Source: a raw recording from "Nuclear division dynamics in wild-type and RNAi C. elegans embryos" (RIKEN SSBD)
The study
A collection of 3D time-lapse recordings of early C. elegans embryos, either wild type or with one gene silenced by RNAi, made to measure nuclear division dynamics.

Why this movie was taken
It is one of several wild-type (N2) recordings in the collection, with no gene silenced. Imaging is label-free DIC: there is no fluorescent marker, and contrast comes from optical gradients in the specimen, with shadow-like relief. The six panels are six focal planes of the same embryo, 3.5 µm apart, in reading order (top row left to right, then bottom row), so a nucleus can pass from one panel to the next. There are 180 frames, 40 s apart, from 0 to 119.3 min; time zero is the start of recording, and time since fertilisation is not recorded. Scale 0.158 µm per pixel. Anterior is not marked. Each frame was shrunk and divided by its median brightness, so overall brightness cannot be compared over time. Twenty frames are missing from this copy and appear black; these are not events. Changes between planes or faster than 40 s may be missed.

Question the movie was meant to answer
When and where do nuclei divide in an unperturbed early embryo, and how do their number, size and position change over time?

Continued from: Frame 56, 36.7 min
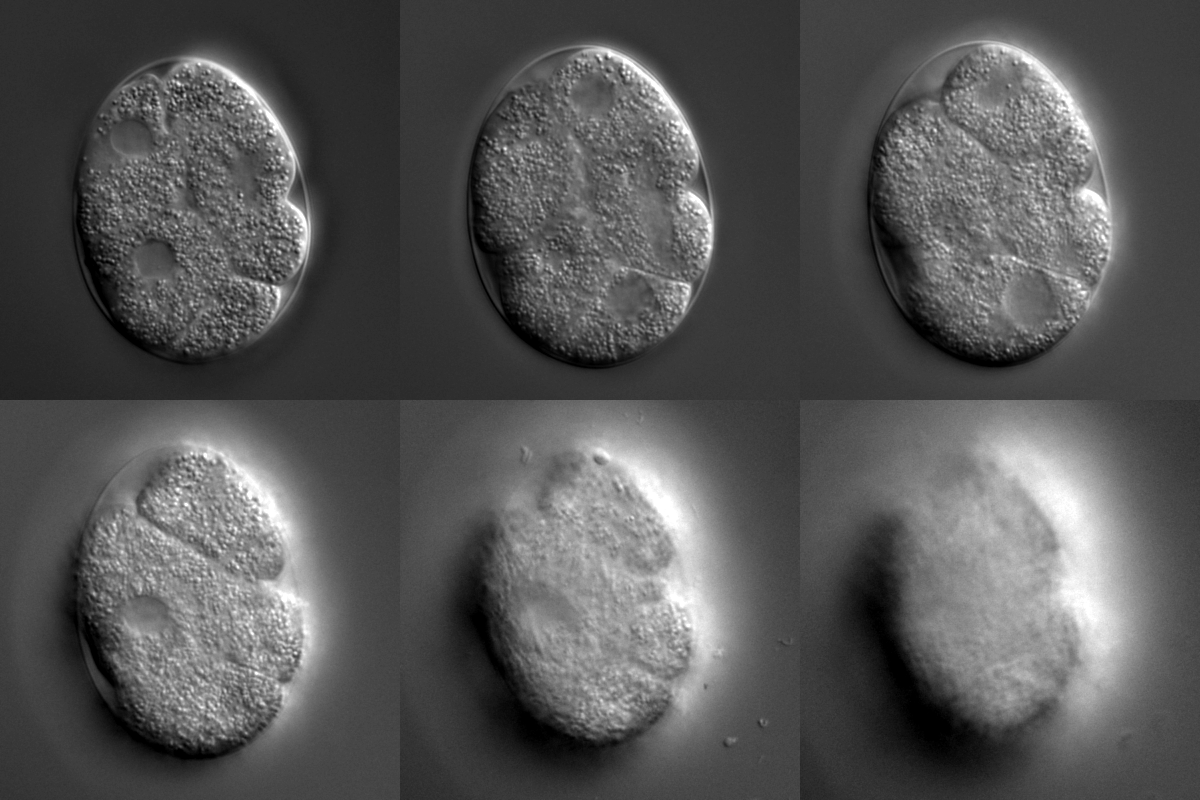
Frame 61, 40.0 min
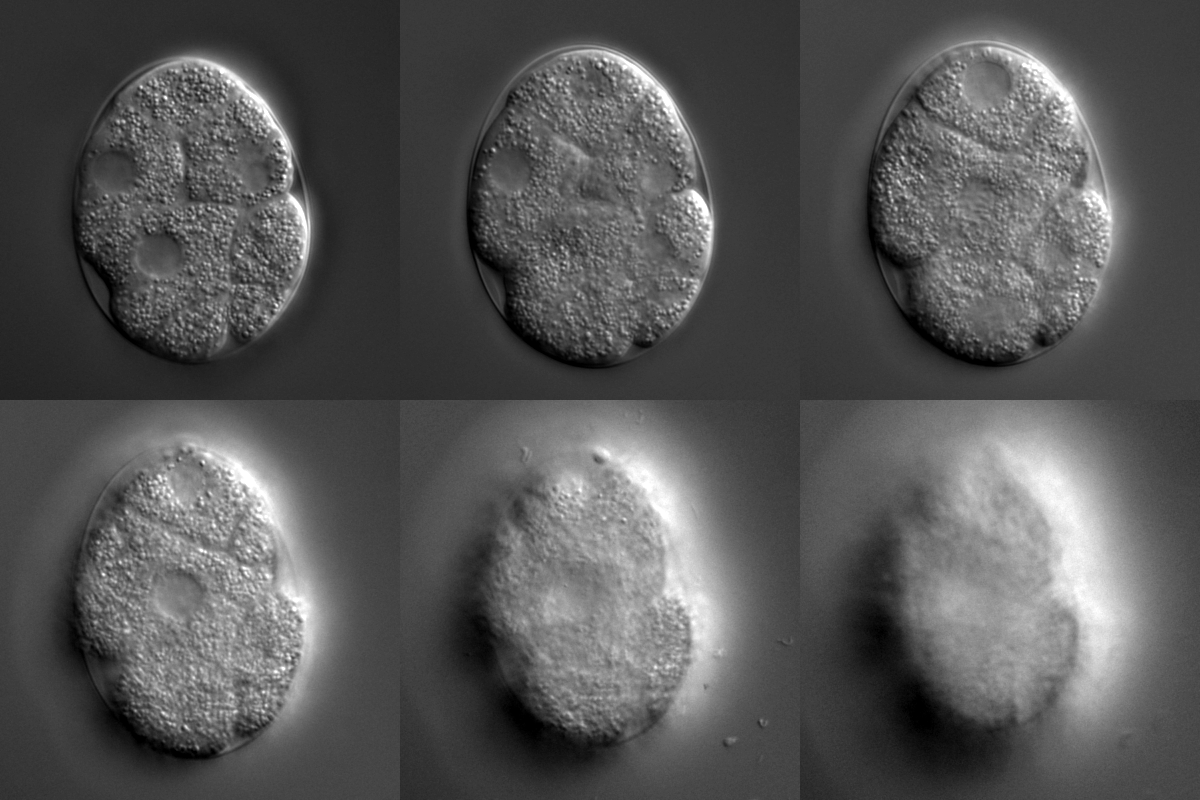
EMS has finished dividing and P2 has entered mitosis, taking the embryo from seven cells toward eight. A membrane separates MS from E by 38.0–38.7 min, and both now show rebuilding nuclei: MS in the shallowest two planes, E just deeper.

P2's nucleus lost its sharp outline at 37.3–38.0 min, probably marking envelope breakdown about three minutes after EMS. It then became a clearing elongated across the posterior end. At 40.0 min a new notch on the posterior-ventral surface suggests that cytokinesis is beginning, cutting off a small cell beside E, probably P3, from a larger dorsal one, probably C. In other work, P2's polarity reverses under MES-1/SRC signalling, placing P3 next to E.

The AB cells remain in interphase but move: ABal spreads across the anterior pole, ABar's nucleus slips posteriorly, and deep ABpl's shifts anteriorly and ventrally. Cortical flow, adhesion and shell confinement probably drive this rearrangement.

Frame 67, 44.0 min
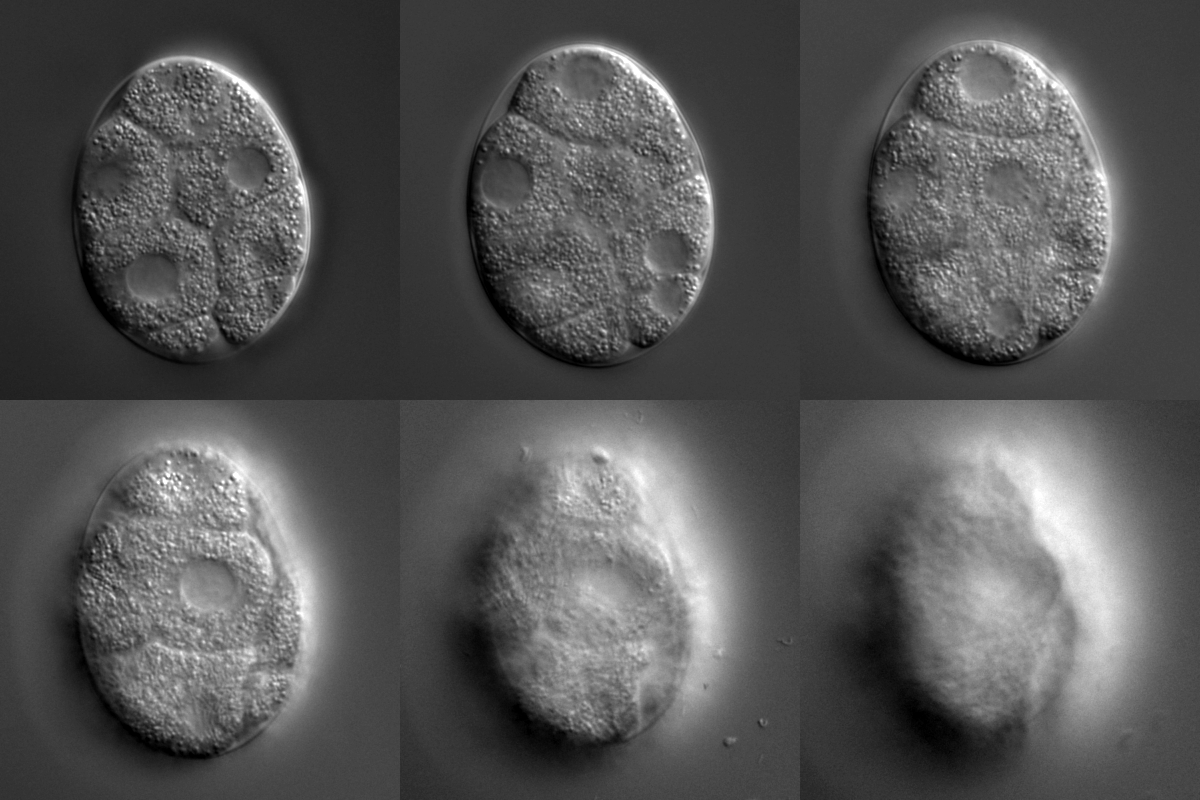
The embryo has completed the P2 division and reached eight cells, all now in interphase. The posterior-ventral notch deepened into a boundary by 41.3 min, and probable P3 and C then rebuilt nuclei. P3's small disc is distinct by 42.7 min beside E's, with a boundary between them, and C's appears nearer the posterior pole by 43.3–44.0 min. P3's contact with E supports the polarity reversal suggested earlier.

The older AB nuclei have swollen, most clearly in ABpr and ABpl, while keeping sharp outlines. Continued import and DNA replication probably drive this growth before the next AB round, but no envelope has visibly broken down.

ABpl's nucleus moves ventrally and its cell spreads across the deep, probably left, side where E's granular cytoplasm was visible at 40.0 min. ABal caps the anterior pole behind a more transverse boundary, and C's edge emerges beside ABpr in shallow planes. Outer notches flatten, suggesting that adhesion and relaxing cortical tension are compacting the cells within the shell.

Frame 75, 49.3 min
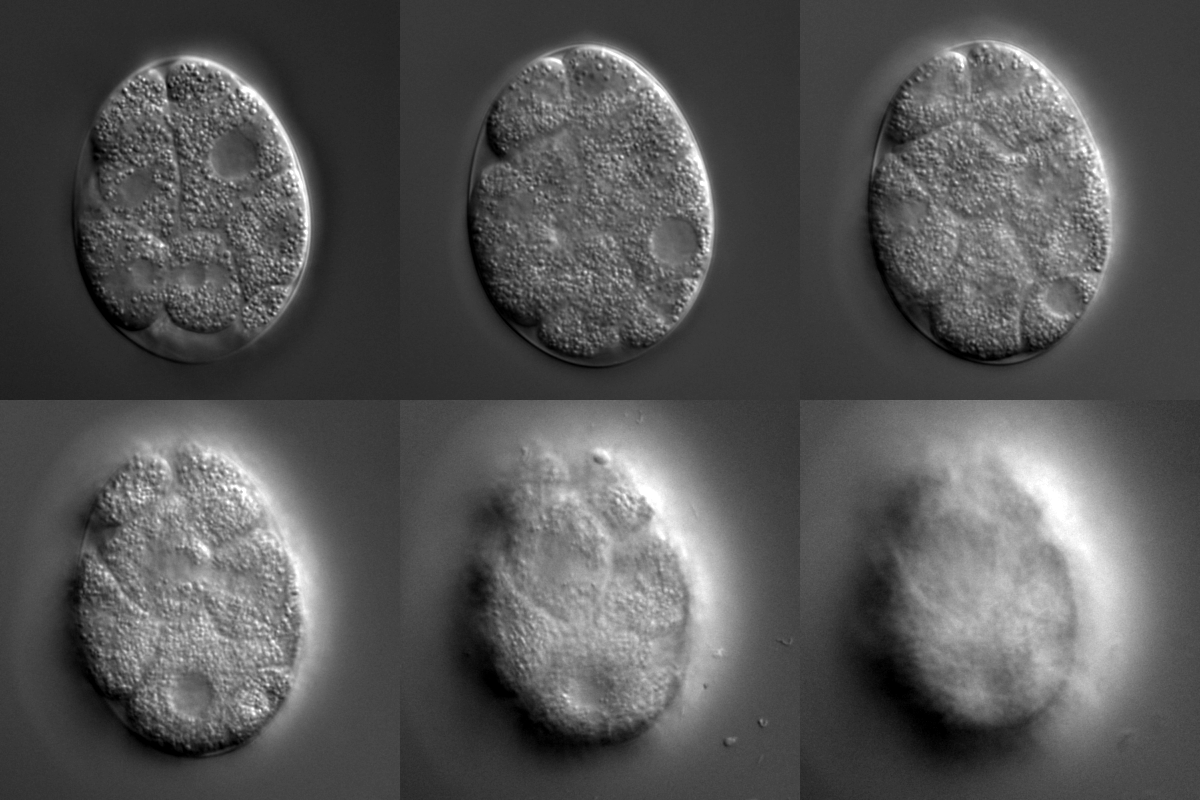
The four AB granddaughters have divided as a nearly synchronous group, taking the embryo toward twelve cells, while MS, E, C and P3 remain undivided. ABal's and ABpl's nuclear outlines blurred by 46.0 min, consistent with envelope breakdown. By 46.7–47.3 min, ABpl and ABpr held yolk-free bands stretched across the long axis, marking their spindles. Furrows appeared between 47.3 and 48.7 min: ABal is notched at the anterior pole, ABpr has split into two cells with small re-forming nuclei, and ABpl is pinched between two lobes. ABar's nucleus has also broken down, but its furrow is less clear.

MS, E and C keep sharp nuclei, and MS's has enlarged. P3's remains small. In other work, higher PLK-1 and CDC-25 in AB descendants helps sustain this lead.

The dividing cells round up, opening a posterior gap under the shell. C's and P3's nuclei shift deeper, probably displaced by ABpr's daughters spreading posteriorly.

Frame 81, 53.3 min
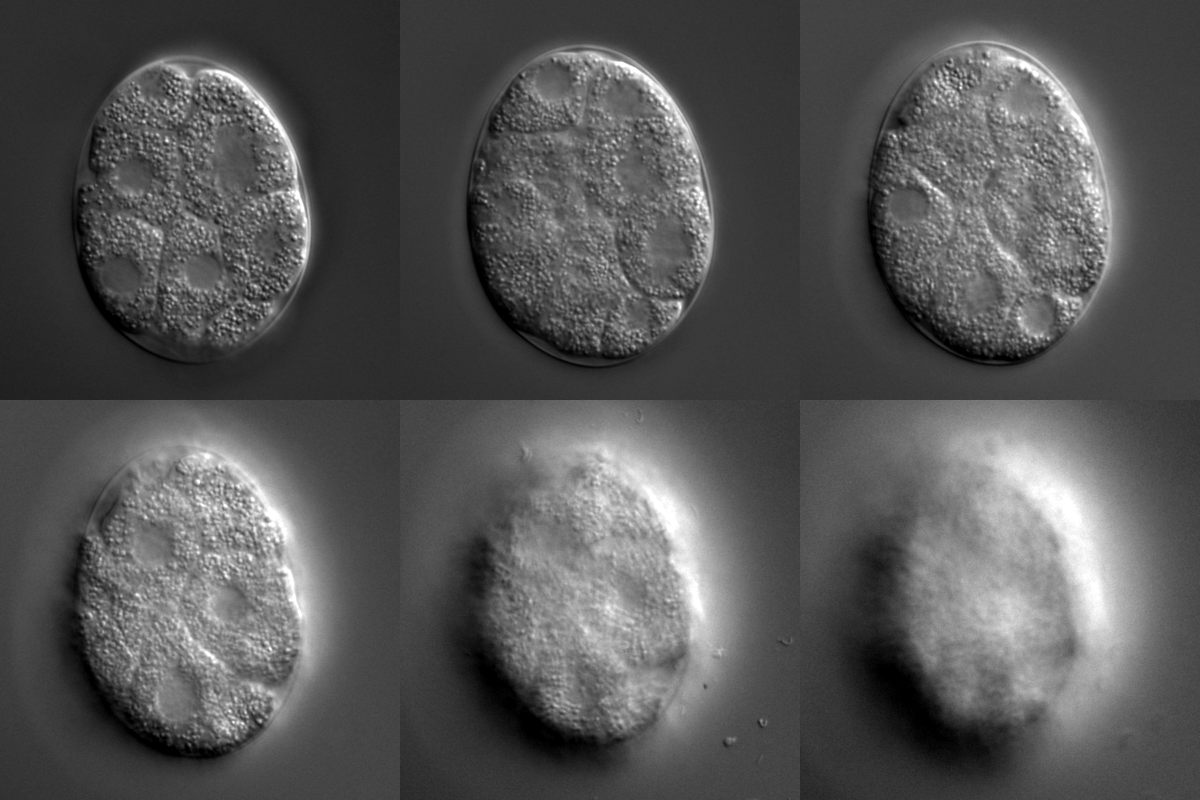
The embryo has completed the AB round and reached twelve cells, and MS and E are now entering mitosis almost together. Eight AB discs have rebuilt and swollen: two at the anterior pole (probable ABal daughters), two shallow ones toward the posterior (ABpr), two in the fourth plane (probably ABpl), and two on the dorsal side, one shallow and one in plane three. The dorsal pair probably belongs to ABar, whose furrow was unclear before, although lineage is inferred from position.

MS and E keep crisp nuclei until about 52.0 min. By 52.7–53.3 min both are larger, softer clearings lengthened along the long axis, consistent with envelope breakdown and spindle assembly; no furrow is visible. C and P3 still have bounded nuclei, so the lag now falls to the P2 descendants.

The new AB cells flatten and the posterior gap shrinks, probably as mitotic cortical tension relaxes. One ABpl daughter settles against the deep ventral side, sharply bounded from C and P3.

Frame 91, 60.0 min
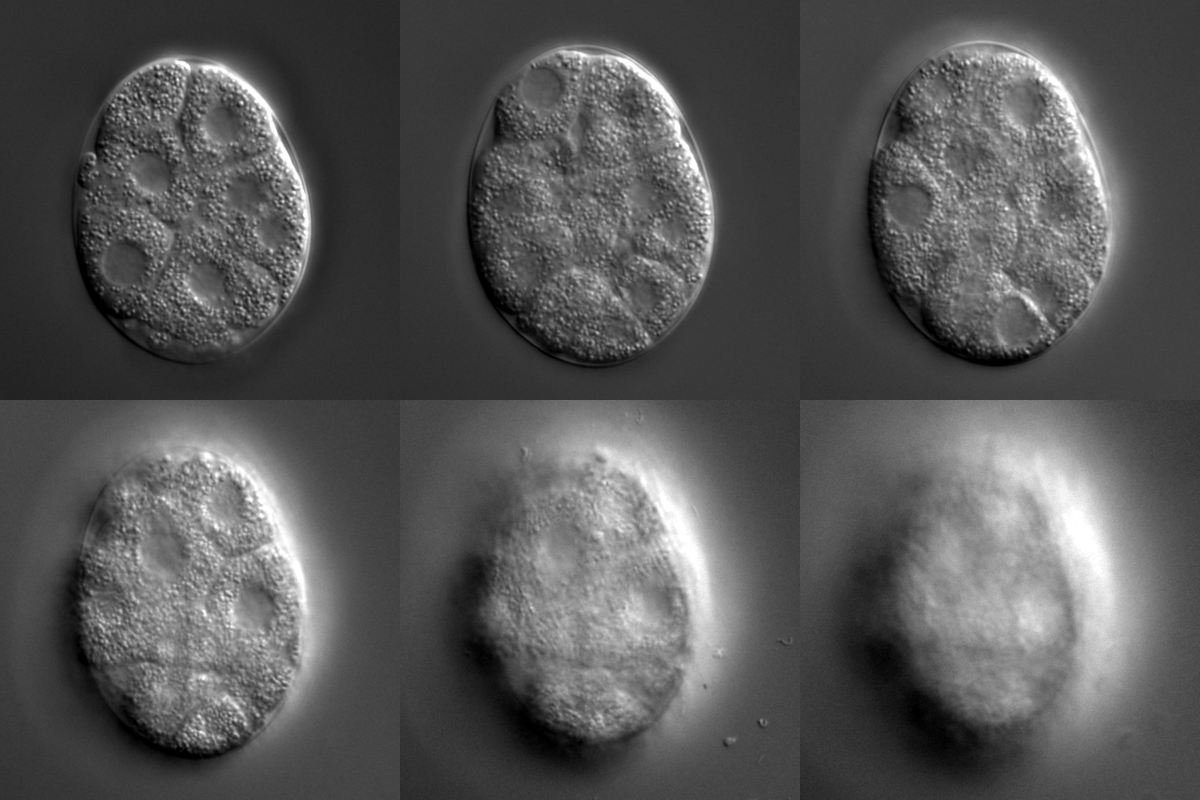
MS, E and then C have divided, taking the embryo from twelve cells to fifteen. E is still a long yolk-free band at 55.3 min; a cleft crosses MS by 56.0 min and boundaries cross both cells by 56.7 min. By 60.0 min smaller discs mark the probable pairs MSa/MSp and Ea/Ep, arranged roughly along the long axis. The ventral bulging and notches then flatten, as expected when mitotic cortical tension relaxes. In other work, Ea and Ep then take a cycle of about 40–42 min, against 22–24 min for MSa and MSp (PMC4152275), and ingress to found the gut, but no ingression is visible here.

C follows its MS and E cousins by about three and a half minutes. Its nucleus is already soft and stretched along the long axis at 58.0 min, consistent with envelope breakdown and spindle elongation, and by 60.0 min the clearing has separated into two with a transverse boundary forming between them in the deeper planes, so C is probably in cytokinesis.

P3 keeps a crisp, enlarged nucleus, so the germline lags even its sister C. The eight AB nuclei remain sharply bounded and swollen, still in interphase or early prophase.

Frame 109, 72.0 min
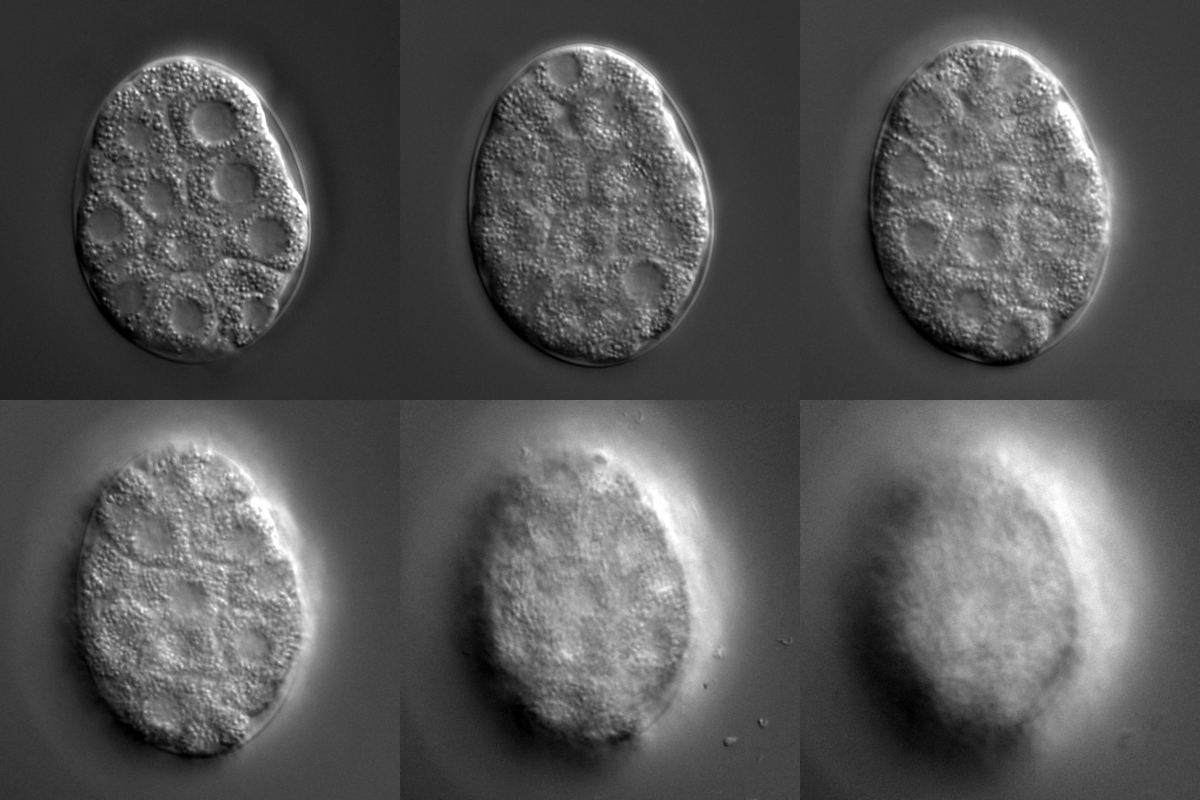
The eight AB cells have divided nearly together, and P3 has probably followed, bringing the embryo to about 24 cells. By 64.0 min most AB nuclear outlines had become soft, enlarged clearings, and by 64.7–65.3 min several were stretched bands. New boundaries and surface notches multiplied by 66.0 min, including a furrow on the deep ventral side, probably in an ABpl daughter, and small nuclei were re-forming. By 72.0 min they are swollen and bounded, and notches have flattened as the cells compact again.

The probable MS and E daughters sit out this round. Three crisp nuclei in a row along the ventral side, probably MSa, MSp and Ea from anterior to posterior, with Ep just deeper, enlarge steadily through the AB mitoses, as expected from their slower cycles. No E ingression is evident.

C's division is now clear: from 61.3 min two small nuclei lie on either side of the boundary that formed at 60.0 min, and both then enlarge. P3 divides last, extending the germline's lag: its nucleus softens at about 64–65 min, and by 67.3 min new clefts isolate small posterior-ventral cells, probably P4 and D.

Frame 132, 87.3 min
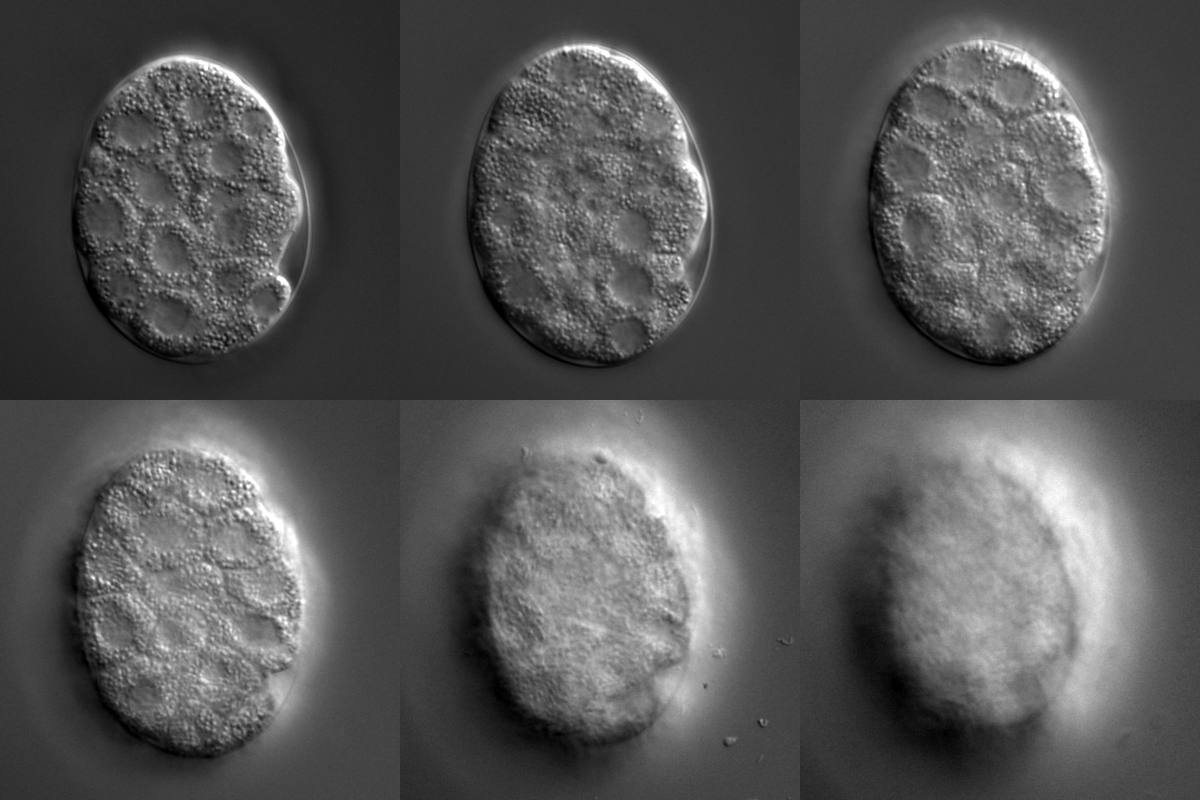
The MS and C daughters have divided and the endoderm precursors have begun to move inward, so gastrulation has started in an embryo of about 28 cells. MSp's nucleus softens by 74.0 min; MSp cleaves from 76.0 min and both MS daughters have split by 76.7 min, with deep clefts between rounded cells on the anterior-ventral side. Four smaller nuclei occupy this region by 80.0 min as the surface smooths. The two C daughters follow: their large nuclei lose their outlines at about 82.7 min and new boundaries cross them by 84.7 min, a cycle of about 24 min.

The Ea nucleus moves about 5.5 µm away from the ventral shell between 72.0 and 87.3 min, and Ep's about 2 µm, while an undivided AB nucleus on the opposite flank shifts by less than 1 µm. In other work, Ea and Ep start to internalise at the 26-cell stage, pulled by apical actomyosin contraction (PMC3583717), and here the movement becomes clear as the MS division brings the embryo to about 26 cells.

A posterior-ventral hollow opens beside a small, rounded cell, probably P4. It is visible in deeper planes from about 77 min, widest there at about 82–88 min, and spreads to the shallowest plane after 82 min. It probably reflects shrinking E surfaces, although rounding neighbours could contribute. The AB nuclei have enlarged, some with softer outlines, suggesting that their next mitosis is near.

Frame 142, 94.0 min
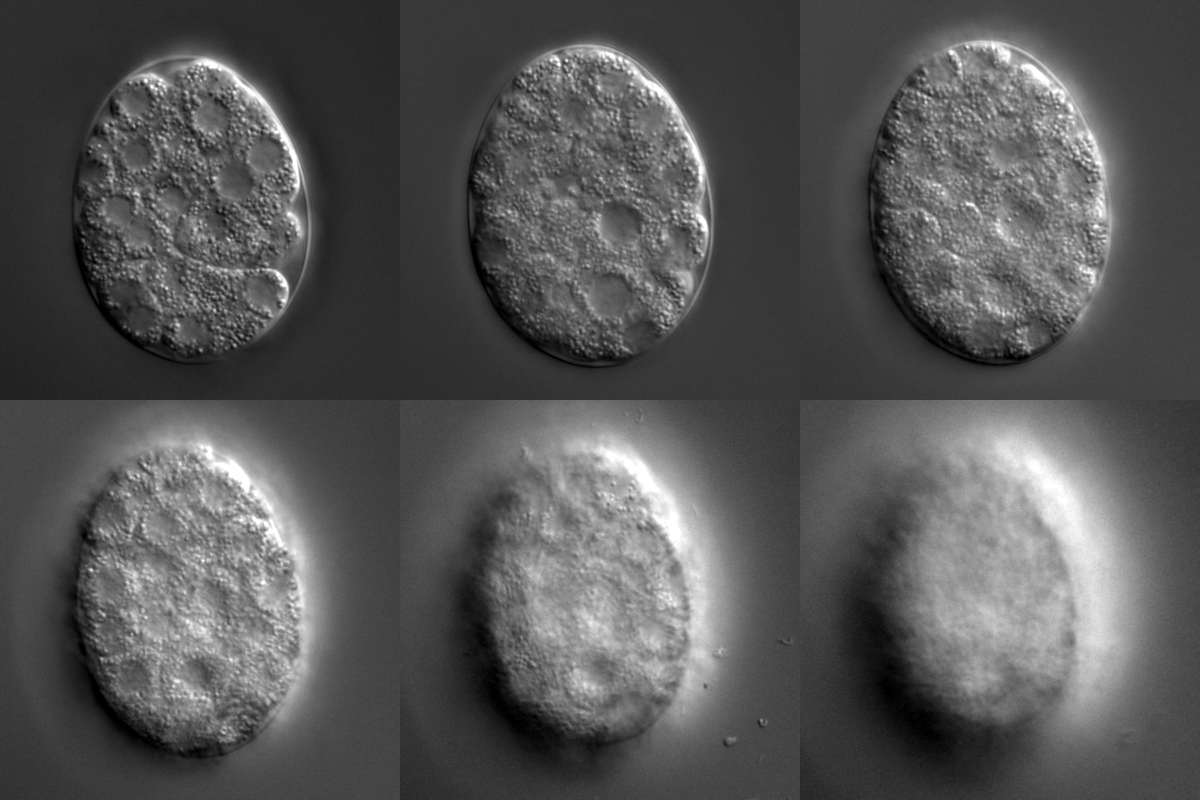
The AB cells have gone through another largely synchronous mitosis, probably taking the embryo to about 44 cells, while the presumed Ea and Ep stay in interphase and become covered. Many large AB nuclei fade between 88.6 and 90.6 min; smaller discs and anterior surface notches follow, and by 94.0 min small nuclei crowd the shallowest plane. This confirms the mitotic approach suggested at 87.3 min, though not every division can be followed. Bounded anterior-ventral nuclei persist through the round, fitting recently divided MS descendants. A large posterior nucleus gives way to smaller ones; its lineage is uncertain.

The two presumed E nuclei remain large and sharp, about 5.5–6 µm across, and keep moving inward: Ea's by about 2 µm more since 87.3 min and Ep's by about 3 µm. A small cell with its own nucleus appears between Ea and the eggshell by 92.0 min, and a curved boundary around Ea's granular cytoplasm sharpens in the shallowest plane. This strengthens the case for gastrulation: apical constriction and neighbouring cells probably combine to seal E inside, although division-driven spreading could contribute.

The hollow closes unevenly. It is largely gone in the deeper planes by 93–94 min, but beside the rounded, probable P4 cell in the shallowest plane it first deepens, to roughly 5–6 µm at about 91 min, and is still open at 94.0 min. That cell keeps its bounded nucleus.

